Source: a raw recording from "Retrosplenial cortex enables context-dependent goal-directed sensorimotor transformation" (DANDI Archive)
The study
Thirsty head-fixed mice learn to lick for water within 1 s of a 3 ms deflection of one whisker, but only while one of two background noises plays (alternating every 20 trials). Licking after a 10 ms tone is always rewarded. The authors study how context changes cortical activity between sensation and movement.

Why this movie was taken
It is one of many sessions imaging left dorsal cortex through the cleared skull, not selected for its content. Widefield jRGECO1a fluorescence (line inferred): brighter means more neuronal population calcium, but blood volume also alters brightness; no haemodynamic correction. Single cells are not resolved. One dF/F panel, each pixel's 25th percentile subtracted, -4.2% (black) to +11.4% (white). Anterior right, lateral up, midline along the bottom; top right corner is outside the brain. Pixels 27.8 µm; 15 raw frames averaged per frame, 0.15 s apart, 0 to 29.85 s. Brown noise (whisker rewarded). Whisker deflections at 2.9, 10.4 and 20.2 s; first licks about 3.3, 11.4 and 21.2 s, with water; no-stimulus trial at 28.7 s, no lick response. Other movements not listed. Approximate positions (x from left, y from top, %): whisker S1 (36,42), whisker S2 (34,26), auditory (26,18), tongue/jaw S1 (61,41), tongue/jaw M1 (74,52), anterolateral motor (80,66), whisker M1/M2 (70,81), retrosplenial (43,90).

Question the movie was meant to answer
Does brightness change around whisker deflections and licking, where and when, and does it differ between trials or without a stimulus?

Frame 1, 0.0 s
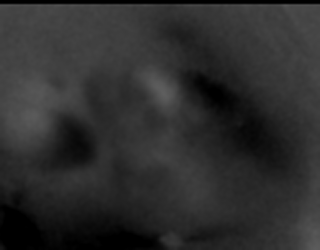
Left dorsal cortex is a sheet of linked areas. Here jRGECO1a reports summed calcium from many neurons and their processes, so brightness follows population activity rather than single spikes. From other work, a whisker deflection drives brainstem and thalamic relays into whisker S1, with S2 and whisker motor cortex following quickly. Licking engages tongue/jaw sensory and motor cortex and the anterolateral motor area. Brown noise now makes the whisker stimulus worth a lick, so the movie tests how a brief touch is followed by activity linked to movement, and whether this differs between trials or without a touch.

No stimulus is due for 2.9 s, and the cortex is in a low but uneven state. Whisker S1 is slightly below its own baseline, by about 1.4%, and S2 is close to baseline, with no focal sensory response. Only a small site between whisker S1 and tongue/jaw S1 is raised, by about 1%; far posterior cortex, probably visual, sits near baseline beside a low patch just medial to it. Signal is 2-3% below baseline in a strip beside tongue/jaw S1 and M1 reaching toward the anterolateral motor area, and in retrosplenial cortex along the midline. That fits quiet orofacial circuits between licks, but blood volume could also darken these regions, particularly near the large midline vessels, and one frame cannot separate the two.

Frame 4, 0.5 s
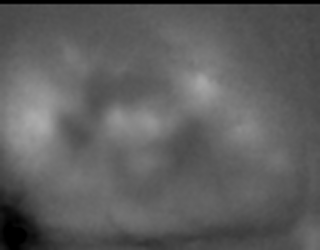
Before any stimulus, the cortex moves into a spontaneous, widespread active state. jRGECO1a signal climbs first in posterior, probably visual, cortex. Then, within about 0.15 s, the strip beside tongue/jaw S1 and M1 flips from below baseline to a focus at the lateral edge of tongue/jaw S1 and weaker ones at tongue/jaw M1 and toward the anterolateral motor area. Last, two patches light up just medial and anterior to the whisker S1 centre, while cortex lateral to it and S2 stay lower, unlike a touch response centred on whisker S1. Retrosplenial cortex also lifts toward the rest.

A flip this quick and regionally distinct points to neuronal calcium more than slow blood volume, which weakens the vascular reading of the earlier dark strip. Linked orofacial areas rising together could reflect an unlisted jaw, tongue or whisker movement, or an internally generated wave; the frames cannot separate them. Such swings are the background against which the touch at 2.9 s must be judged.

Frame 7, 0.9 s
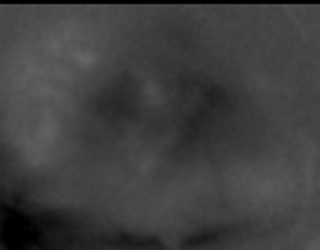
The spontaneous burst collapses area by area, so linked sensory and motor circuits were active together only briefly. By 0.6 s the foci at the lateral edge of tongue/jaw S1 and at tongue/jaw M1 are gone, and the strip beside them is below baseline again. The paired patches medial and anterior to whisker S1 give way to a single focus between whisker S1 and tongue/jaw S1, which fades almost completely by 0.9 s. Posterior, probably visual, cortex stays high through 0.6 s and then declines, while medial frontal cortex near whisker M1/M2 stays slightly above the lateral orofacial strip.

The shifting focus probably reflects successive neuronal groups firing, from a body movement or a travelling wave. As firing stops, calcium is cleared and jRGECO1a dims; inhibition may hasten this, though blood volume could add to the dark strip. Whisker S1 is now below baseline, so the cortex has a low state to return to between bursts, without any stimulus.

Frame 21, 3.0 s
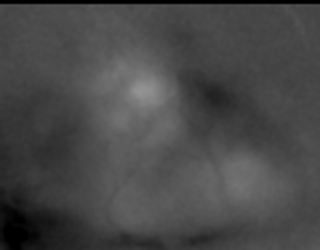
Touch now drives whisker cortex that had just gone quiet. Before it, posterior, probably visual, cortex swings repeatedly, reaching the display floor near 1.5, 1.95 and 2.4 s with partial recoveries between. Tongue/jaw cortex swings too, about 3% below baseline at 1.35 and 1.95 s and briefly active at 2.1 s. Swings that quick fit neurons falling silent together more than slow blood volume. Awake mice show spontaneous bouts of about 5 Hz in visual cortex (PMC12894671), which 0.15 s sampling could make look slower.

A focus stands just anterior to whisker S1 from about 2.25 to 2.7 s, but it collapses at 2.85 s, when whisker S1 and S2 are below baseline. At 3.0 s, about 0.1 s after the deflection, whisker S1 jumps by nearly 4%, peaking at almost 5% just anterior to its centre, with S2 up by about 2.7% and whisker M1/M2 by about 2%. This reignition probably reflects thalamic drive from the touch and its spread to motor cortex before the first lick, near 3.3 s. It lies close to the earlier spontaneous focus, so the ongoing wave could contribute, and one trial cannot separate them.

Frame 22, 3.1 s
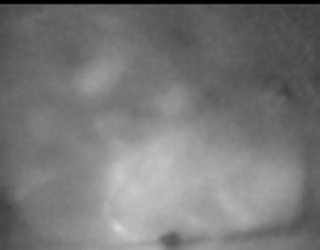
Within about 0.25 s of the touch, and before the first lick near 3.3 s, activity becomes a broad medial and frontal event. jRGECO1a signal climbs from near baseline to roughly 6-7% across cortex medial to whisker S1, probably limb and trunk somatosensory and parietal areas, and into retrosplenial cortex. It also rises strongly in whisker M1/M2, and the earlier frontal patch merges into this sheet. So large a rise within one 0.15 s step fits synchronous firing better than a blood volume response, although the tiny bright spot by the midline may be a vessel or brain movement.

The focus between whisker S1 and tongue/jaw S1 fades to a weaker patch nearer tongue/jaw S1, while another brightens posterolateral to whisker S1, near S2. Whisker S1's centre gains only modestly. Tongue/jaw areas lag the medial areas, so this probably reflects arousal, whisking or body movement and lick preparation following the touch, rather than licking itself; unlisted movement could also contribute.

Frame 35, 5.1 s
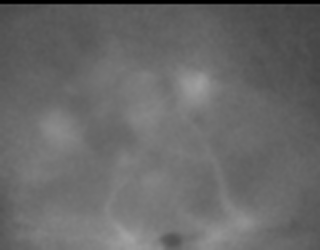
Licking and water intake now bring orofacial cortex fully into the event. By 3.3-3.5 s, at and just after the first lick, the tongue/jaw S1 focus is strong and activity has spread across tongue/jaw M1 and the anterolateral motor area. This fits motor drive plus sensory return from tongue, jaw and water, but the orofacial rise had begun by 3.1 s, so part of it probably belongs to the spread that follows touch. The medial wave was strong before the lick, so licking did not start it. A second, separate peak, probably limb and trunk S1, is brightest at 3.8 s, suggesting posture or forepaw movement. Much of whisker S1 stays relatively dim, at 2-3%, so the peak no longer resembles a touch response.

From 3.9 s the medial sheet fades gradually, from about 6% to half that by 4.8-5.1 s, as firing subsides and calcium clears. The lateral tongue/jaw S1 focus persists and regains strength at 5.1 s, possibly with continued licking, while a posterior patch, probably visual cortex, also returns. Most areas are still 2-4% above baseline and thin branching vessels stand out, so blood flow or oxygenation probably contributes to this late phase.

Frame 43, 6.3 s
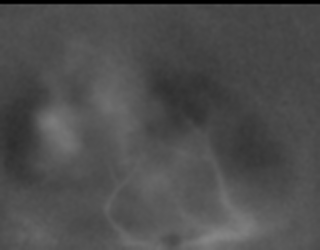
Whisker S1 now becomes more active with no whisker deflection. As the lateral tongue/jaw S1 focus fades, jRGECO1a signal in whisker S1 rises from a residual 2.7% to about 4% at 5.4 s, and a focus just anterior to the centre reaches about 5% at 5.7 s before fading by 6.0-6.2 s. The peak is about as high as just after the touch, but the centre gains only about 1.4%, against nearly 4% in one step after the touch, because this event rides on a raised level. It could be sensory return from self-generated whisking or a spontaneous wave; without whisker tracking they cannot be separated. S2 hardly changes, unlike after the touch.

Silence then moves between areas. Posteromedial cortex, probably medial visual and retrosplenial, plunges well below baseline at 5.8 s and recovers by 6.0-6.2 s, too fast for blood volume alone, so neurons there probably fell silent together. The posterior visual patch rebuilds beside it, while tongue/jaw S1, tongue/jaw M1 and nearby anterolateral motor cortex dip slightly below baseline by 6.3 s, consistent with a pause in licking. Vessels remain conspicuous throughout, so a slower vascular component probably persists underneath.

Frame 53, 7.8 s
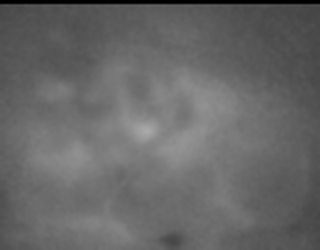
Orofacial cortex falls into a deep, shared silence and then rebounds, with no whisker deflection due until 10.4 s. From 6.3 to 6.8 s, jRGECO1a signal sinks across tongue/jaw S1, the cortex between it and whisker S1, and tongue/jaw M1 toward the anterolateral motor area, reaching the bottom of the scale in S1. By 7.4 s the same S1 territory is above baseline. That turnaround is too fast for blood volume alone, so neurons probably stopped and restarted together, as in the slow oscillations of quiet wakefulness. A pause in licking, suggested earlier, could contribute but would not by itself explain so sharp a rebound.

The rebound is strongest in a focus just anterior and medial to whisker S1, which persists while activity spreads to surrounding somatosensory and frontal cortex by 7.8 s. Small patches within tongue/jaw S1 dim again, so its neurons are not all in step. Posterior, probably visual, cortex peaks at 6.6 s, fades, then returns with the wider rise. Renewed movement could also drive this recovery.

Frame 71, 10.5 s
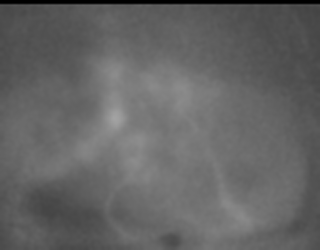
The second touch reaches whisker cortex, about 0.9 s before the first lick near 11.4 s. At 10.5 s a compact jRGECO1a focus stands at the whisker S1 centre, with a weaker one at S2, probably thalamic drive plus exchange between the two areas. Whisker S1 had been fading, from about 4% at 9.9 s to 2% at 10.35 s; the touch reverses this and adds about 2.3%, a smaller but more compact step than after the first touch. The whisker M1/M2 streak predates it and partly follows a vessel.

Cortex had also surged without any stimulus. The earlier rebound shifts to lateral tongue/jaw S1 at 8.2 s and fades, then orofacial and whisker S1 fire at 9.2-9.4 s while visual and posteromedial cortex fall. By 9.6 s this reverses, and by 9.9 s probable limb/trunk S1, retrosplenial cortex and whisker M1/M2 reach 5-6%, with a band over whisker S1 and S2, before fading. This closely resembles the surge after the first touch, though it builds over a few tenths of a second instead of one step. So these areas can be recruited together without a deflection, by arousal or an unlisted movement. Posteromedial cortex is low again after the touch, and no broad medial surge has followed yet.

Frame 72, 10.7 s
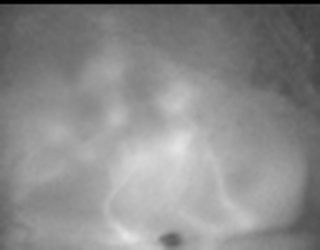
The touch again gives way to a broad medial and frontal surge, in the same order as in the first trial. Within 0.15 s, jRGECO1a signal climbs from about 2-3% to 7-8% across probable limb and trunk S1, parietal and retrosplenial cortex. It peaks in probable limb S1, medial to tongue/jaw S1, and rises less in whisker M1/M2 and frontal cortex. Tongue/jaw S1 also climbs, from 3.5% to about 6%. Whisker S1 keeps its focus but gains only about 1.4%, so its early lead is overtaken.

This surge comes about 0.3 s after touch in both trials, yet the first lick is still about 0.7 s away here, against about 0.2 s before. That ties it to touch more than to lick onset and weakens the idea that it is mainly lick preparation. Arousal, whisking or a body movement set off by the touch probably recruits these areas together. The similar pattern at 9.9 s was smaller and built more slowly, so touch seems to trigger abruptly a pattern that can also arise by itself. The bright curved vessels and altered texture outside the brain suggest some brain movement adds to the signal.

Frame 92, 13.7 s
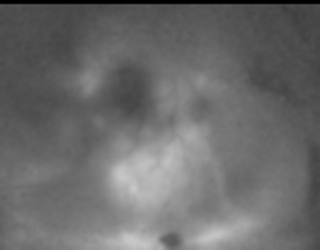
Orofacial cortex is active well before the lick, and probable body movement then recruits separate somatosensory areas. At 10.8 s, 0.6 s before the first lick, tongue/jaw S1 already reaches about 7%, while jRGECO1a signal in the medial surge is strongest, near 10%, in probable limb S1. By 11.5-11.7 s, just after the lick, the limb focus has dimmed and tongue/jaw S1 has gained only about another 1%. Motor drive and sensory return may add that last step, but most of the orofacial rise followed the touch.

Probable hindlimb/trunk S1, more posteromedial, then flares by 12.2 s, exceeding the 11.4% display limit until about 12.5 s. It dips by 12.9 s, and a second burst at 13.2 s is strongest toward probable forelimb S1 before weakening by 13.7 s. Stepping or a posture change is a likely cause, and altered texture outside the brain at 13.2-13.5 s fits movement.

A band near S2 outlasts the whisker S1 focus and reaches briefly into auditory cortex at 13.2 s, while cortex just anterolateral to whisker S1 falls to about baseline. The late, region-specific peaks argue against touch alone; blood volume may prolong them.

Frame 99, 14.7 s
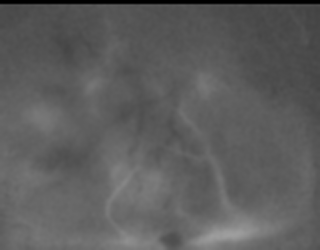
The second trial's long somatosensory event ends here: medial cortex falls to half its peak about 3.7 s after touch, against about 2 s in the first trial. Probable hindlimb/trunk S1 briefly broadens toward medial whisker cortex at 13.8-14.0 s, while a separate patch between S2 and auditory cortex brightens and peaks at 14.1 s. Limb/trunk signal drops steeply from 14.1 s and is largely gone by 14.7 s. That fits firing stopping and calcium clearing, perhaps as a movement ends. The longer duration probably reflects behaviour after the lick rather than a longer touch response, because the whisker S1 centre stays low, at 1-2.5%. Only a small focus at its posteromedial edge lights up, at 14.2-14.4 s, as the sheet dissolves.

Areas still do not switch off together. The lateral tongue/jaw S1 focus outlasts the sheet, possibly with residual licking, while a posterior patch, probably visual cortex, emerges by 14.4-14.6 s and the cortex just medial to it dips at 14.7 s. Branching vessels reappear as the neuronal signal falls, as after the first trial. The bright streak near the midline beside whisker M1/M2 barely fades, so it is probably partly vascular.

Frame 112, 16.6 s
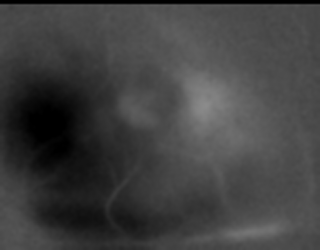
Visual cortex falls abruptly silent while orofacial and adjoining whisker cortex are active, with no whisker deflection due until 20.2 s. Activity first shifts backward: the cortex from whisker S1 to tongue/jaw S1 dims at 15.0-15.3 s while posterior, probably visual, cortex brightens until about 15.5 s. A focus then forms at the posteromedial edge of whisker S1, and by 16.4 s jRGECO1a signal has risen across tongue/jaw S1 and the cortex between it and whisker S1.

Within about 0.3 s, posterior cortex then drops from near baseline to the display floor, and the loss extends through posteromedial and probably retrosplenial cortex. Tongue/jaw S1 stays active at 3-4%. Only a weak focus remains anteromedial to whisker S1, whose centre has slipped just below baseline. This resembles the opposition seen at 9.2 s, so it is probably a recurring regional down state of quiet wakefulness, too fast for blood volume alone. Unlisted orofacial movement could drive the anterior rise. The frontal vessels fade more gradually, fitting a slow vascular tail.

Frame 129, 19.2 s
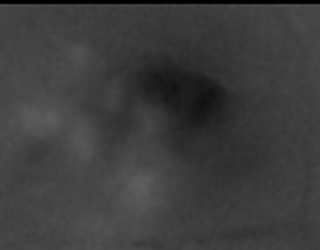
The silence in visual cortex lifts and returns within 0.3 s, whisker S1 then goes quiet, and after a rebound orofacial cortex falls silent, so down states visit areas in turn without any whisker deflection. Visual signal recovers to near baseline at 16.8 s, hits the display floor again at 16.95 s with posteromedial cortex along the midline, and climbs back by 17.2 s. A repeat this quick fits rhythmic firing. In awake mice, visual and retrosplenial cortex share bouts of about 5 Hz (PMC12894671), which this sampling would blur. Whisker S1 sinks to about 2% below baseline at 17.1 s.

jRGECO1a signal then rises in two foci of about 4%, just anterior to whisker S1 and in tongue/jaw S1, at 17.9 s. Only a band from lateral tongue/jaw S1 to tongue/jaw M1 remains at 18.0-18.3 s. It shrinks to a tongue/jaw S1 focus by 18.8 s, and between 18.9 and 19.2 s that territory and the cortex toward whisker S1 fall well below baseline. This repeats the orofacial silence at 6.8 s, and probably reflects shared pauses in firing, though the end of an unlisted jaw or tongue movement could contribute. Weak patches persist in visual and probable trunk/parietal cortex.

The midline frontal streak fades over about 2 s, supporting a slow vascular tail.

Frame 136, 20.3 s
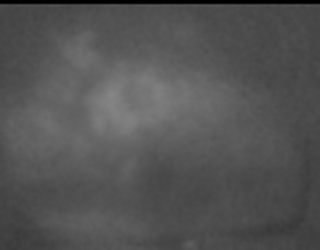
The third touch lands on cortex already climbing out of silence, and whisker S1 responds clearly. The orofacial down state lifts between 19.4 and 19.8 s. Small foci first appear along the posteromedial edge of whisker S1 and in posterior, probably visual, cortex. They then give way to a patch just anterior to the whisker S1 centre, which moves toward tongue/jaw S1 by 20.1 s, probably as a spontaneous wave or from unlisted whisking.

At 20.3 s, about 0.1 s after touch, jRGECO1a signal jumps at the whisker S1 centre, from near baseline to the brightest site. This fits thalamic drive better than simple continuation of the wave, which had been moving away. But the rise also spans the cortex anterior to it and reaches tongue/jaw S1, so it is less compact than at 10.5 s, and wave and touch probably overlap. The patch near auditory cortex predates it.

Probable hindlimb/trunk cortex stays near baseline and no medial surge has appeared, matching this stage of trial two. The first lick is still 0.9 s away, so it cannot account for the rise.

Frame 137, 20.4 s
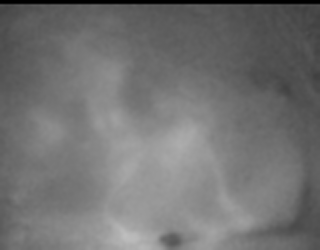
The broad medial and frontal surge follows touch for a third time, within about 0.25 s, while the first lick is still about 0.8 s away. In one 0.15 s step, jRGECO1a signal climbs from near baseline to about 5-6% across probable limb and trunk S1, parietal and retrosplenial cortex. It peaks medial to tongue/jaw S1, in probable limb S1, and whisker M1/M2 joins.

Whisker S1, the brightest site at 20.3 s, gains little and is overtaken. Its activity narrows to a band reaching toward S2, while cortex just anterior stays comparatively dim, so the ongoing wave there did not grow into this surge. Posterior, probably visual, cortex rises moderately.

Three repeats from different starting states, with different lick delays, strengthen the link to touch rather than lick onset. Touch-evoked arousal, whisking or a body movement is the likely route. Sharp vessel arcs, a dark midline spot and altered texture outside the brain suggest brain movement contributes.

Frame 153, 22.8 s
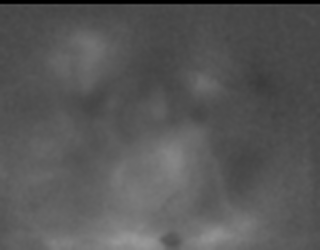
The third touch follows a similar sequence to the earlier trials: limb cortex before the lick, then probable hindlimb/trunk S1, and here it shows most clearly that licking adds orofacial activity. jRGECO1a signal in probable forelimb S1 peaks near 20.6 s, stays high to 21.0 s and is already fading at about 21.1 s, just before the first lick at 21.2 s, so licking cannot have driven it. Tongue/jaw S1, which had risen to 4.5% after touch and sagged to about 3%, doubles to nearly 6% at 21.3 s, fitting motor drive plus sensory return from tongue and water, and is fading by 21.6 s. Hindlimb/trunk S1 has its late peak near 21.9-22.1 s, probably from a posture change, while cortex around the whisker S1 centre stays dim and a band near S2 brightens.

The medial sheet then falls, from about 5% at 22.0 s to 2% by 22.8 s, with a brief upturn at 22.6-22.7 s, halving about 2.3 s after touch, closer to trial one than trial two. The altered texture outside the brain settles over the same step, supporting the end of a body movement. A patch appears over auditory cortex, with no listed tone, so its cause is unclear. The midline frontal streak fades more slowly, probably partly vascular.

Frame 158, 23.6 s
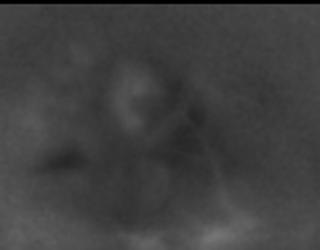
The third trial's event finishes winding down, and the cortex returns to weak, local, out-of-step swings. The remaining limb/trunk S1 signal fades to near baseline by 23.1 s, about 2.9 s after touch. The auditory patch and the lateral tongue/jaw S1 focus dwindle over the next few tenths of a second, as firing subsides and calcium clears.

Cortex beside whisker S1 stays mildly active: a small focus at its anterior edge appears at 22.9 s, shifts posteriorly, and by 23.6 s is an arc beside the whisker S1 centre, only about 1% above baseline. This comes over 3 s after touch and is much weaker than the late rise after trial one, so it is probably a spontaneous wave or whisking.

Activity meanwhile dips mildly, to about 1% below baseline, in cortex around tongue/jaw S1 and in adjoining limb cortex, and in a small wedge of probable visual cortex that sharpens in the last 0.15 s. These dips are far shallower than the earlier orofacial and visual silences, so they may be weak local down states or a small vascular undershoot; a licking pause could add to the orofacial one. The midline frontal streak and fine vessels persist, fitting a slower vascular tail.

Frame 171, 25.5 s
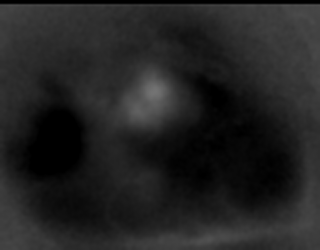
Cortex falls into the most widespread silence so far, with no touch and no whisker deflection listed nearby. Posterior, probably visual, cortex first fires a brief burst at 23.9 s, then leads the fall: its neurons drop to the display floor at 24.75 s and again at 25.05 s, with partial or full recoveries between, an alternation like that seen at 16.6-17.0 s. Whisker S1 builds to nearly 3% at 24.9 s, probably a spontaneous wave or self-generated whisking.

Orofacial neurons shut down next: jRGECO1a signal along tongue/jaw S1 and M1 drops from near baseline at 24.9 s to close to the display floor by 25.2 s, when visual cortex is briefly back above baseline. Within another 0.3 s the loss spreads through frontal and limb cortex, and visual cortex plunges once more, so about half the cortex is low together. The area beyond the brain hardly changes, so dimmer illumination is unlikely, and the speed argues against blood volume alone.

Visual and orofacial silences are thus out of step at first and coincide only at 25.5 s, as they briefly did near 1.95 s, so they have no fixed opposition. A focus of nearly 3% lights up between whisker S1 and tongue/jaw S1 at 25.5 s, where signal was near or below baseline 0.15 s before, so even this probable down state leaves some circuits able to fire.

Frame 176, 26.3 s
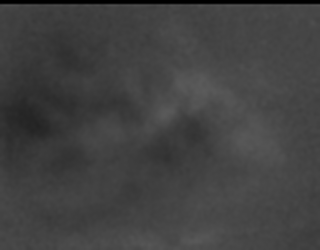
The widespread silence reaches its deepest point and then lifts area by area, with no touch to end it. At 25.6 s, neurons across tongue/jaw S1 and M1 toward the anterolateral motor area are at or near the display floor, the visual silence has widened, well over half the cortex is more than 2.5% below baseline, and the focus beside whisker S1 has collapsed to about baseline. Within 0.15 s, jRGECO1a signal recovers in medial frontal, limb and retrosplenial cortex. Tongue/jaw M1 follows, tongue/jaw S1 climbs back above baseline between 26.1 and 26.3 s, and visual cortex is last, still a faint dip of about 1.4%.

So quick a return fits neurons resuming firing after a down state better than blood volume. The firing beside whisker S1 was brief: only weak activity remains, shifted to the medial edge. Tiny patches near auditory cortex flicker on at 25.8-25.9 s, and a retrosplenial strip dips briefly at 26.1 s, so restarting is patchy.

By 26.3 s a band from tongue/jaw S1 toward tongue/jaw M1 is only about 1% above baseline, much weaker than the rebound at 7.4-7.8 s. A down state therefore need not end at once in a strong burst.

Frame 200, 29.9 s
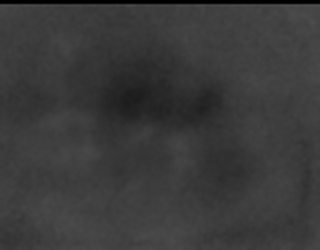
With no touch delivered, the cortex keeps alternating between spontaneous activity and silence, and no broad medial surge is seen. After the last down state, tongue/jaw S1 reaches about 2% at 26.4 s, and activity spreads over tongue/jaw S1, the cortex toward whisker S1 and probable visual cortex, peaking near 3-4% at 27.2 s. It then narrows to a focus just anterior to whisker S1, strongest at 27.8 s. By 28.1 s activity has shifted to posterior and retrosplenial cortex as this focus goes out.

Orofacial cortex and the cortex toward whisker S1 fall to about 2.5% below baseline by 28.4-28.5 s, before the no-stimulus trial at 28.7 s, so the trial did not cause it; the whisker S1 centre also dips, to 1.3% below. Tongue/jaw S1 and neighbouring cortex recover to about 2% at 29.1 s, an ordinary rebound, and weaken by 29.3 s. Limb, trunk and retrosplenial cortex stay within about 1% of baseline. After each touch these areas were strongly active at this delay, so their absence, without a lick response, strengthens the link to touch and what follows it, though this is a single trial started in a low state.

By 29.9 s the same sensory areas are low again, consistent with recurring down states; unlisted movement could contribute.

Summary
The cortex is a set of linked sensory and motor areas whose summed activity jRGECO1a reports. Between trials they fire and fall quiet in turn. Visual cortex dropped repeatedly at 1.5-2.4 s, twice at 16.6-17.0 s and again from 24.75 s; orofacial cortex fell at 6.8 and 19.2 s; both were silent at 25.5 s. Most swings took a few tenths of a second, fitting population firing better than blood volume.

Touches at 2.9, 10.4 and 20.2 s met this ongoing activity. Whisker S1 rose within about 0.1 s in all three, by about 4, 2 and 3%, the largest step coming in trial one from a quiet state and the most compact in trial two. Limb/trunk S1, parietal, retrosplenial and whisker motor cortex surged about 0.15 s later, before any lick. This probably reflects touch-triggered arousal, whisking or body movement. Tongue/jaw cortex began rising with the surge and in trial two was near its maximum 0.6 s before the lick; only trial three shows a clear extra rise at the lick. Limb or hindlimb/trunk S1 then flared, probably with posture changes, and the medial signal halved 2-4 s after touch. Lingering vessel signal probably reflects slower vascular change.

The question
Partly. Brightness changed after all three deflections: first at whisker S1 (3.0, 10.5, 20.3 s), then across medial and frontal cortex (3.1, 10.7, 20.4 s), with tongue/jaw S1 rising alongside and, in trial three, again at the lick (21.3 s). The three largest one-step rises in limb cortex in the clip (about 5-6% in 0.15 s, the next 2%) all followed touch. The surge kept its delay from touch although first licks came about 0.4-1.0 s after it, so lick onset did not set its timing. A slower, smaller surge with nearly the same layout arose without a listed stimulus (9.6-10.0 s), so the pattern is not unique to touch. Trials differed in starting state, whisker S1 focus and duration, longest in trial two. The no-stimulus trial showed no surge (28.7-29.9 s), but it is a single trial begun in a low state.

Another recording from this mouse agrees: a touch in the unrewarded noise without a lick response was followed by a limb surge (about -3% to +7%), and a lick without a touch was not. In a tdTomato control mouse, limb cortex never stepped by more than 0.7%, which argues for calcium, though that mouse did not lick within the clip. Spontaneous waves, untracked movement, brain motion and blood volume remain mixed in, and with one noise here context cannot be judged.

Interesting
Visual cortex dropped while orofacial cortex fired at 9.2 and 16.6 s, yet both were low at 1.95 and 25.5 s, and outside the trials the two were almost uncorrelated (0.15), so there is no fixed opposition. Visual drops recurred 0.3-0.45 s apart, sometimes with retrosplenial cortex. They could be sparse samples of the 5 Hz bouts these two areas share in awake mice (PMC12894671). I am confident of the repeats, less of the rhythm, which 0.15 s averaging cannot resolve. The unaveraged frames, with pupil video and haemodynamic correction, would test it.

Cortex just anterolateral to whisker S1 stayed dim while limb/trunk cortex or a band near S2 was active (13.7, 20.4 s). Local inhibition could hold it down during movement, or it may simply not be recruited. I have low to moderate confidence. Imaging inhibitory and excitatory cells separately, then silencing the inhibitory cells, would separate these.

The surge at 9.6-10.0 s matched the layout of the touch surges (spatial correlation 0.80-0.87) without a listed stimulus or lick. Touch may therefore trigger a general arousal or movement pattern rather than a whisker-specific one. The event is clear; its cause is uncertain. Whisker, face and body video, with trials sorted by movement, would test this.

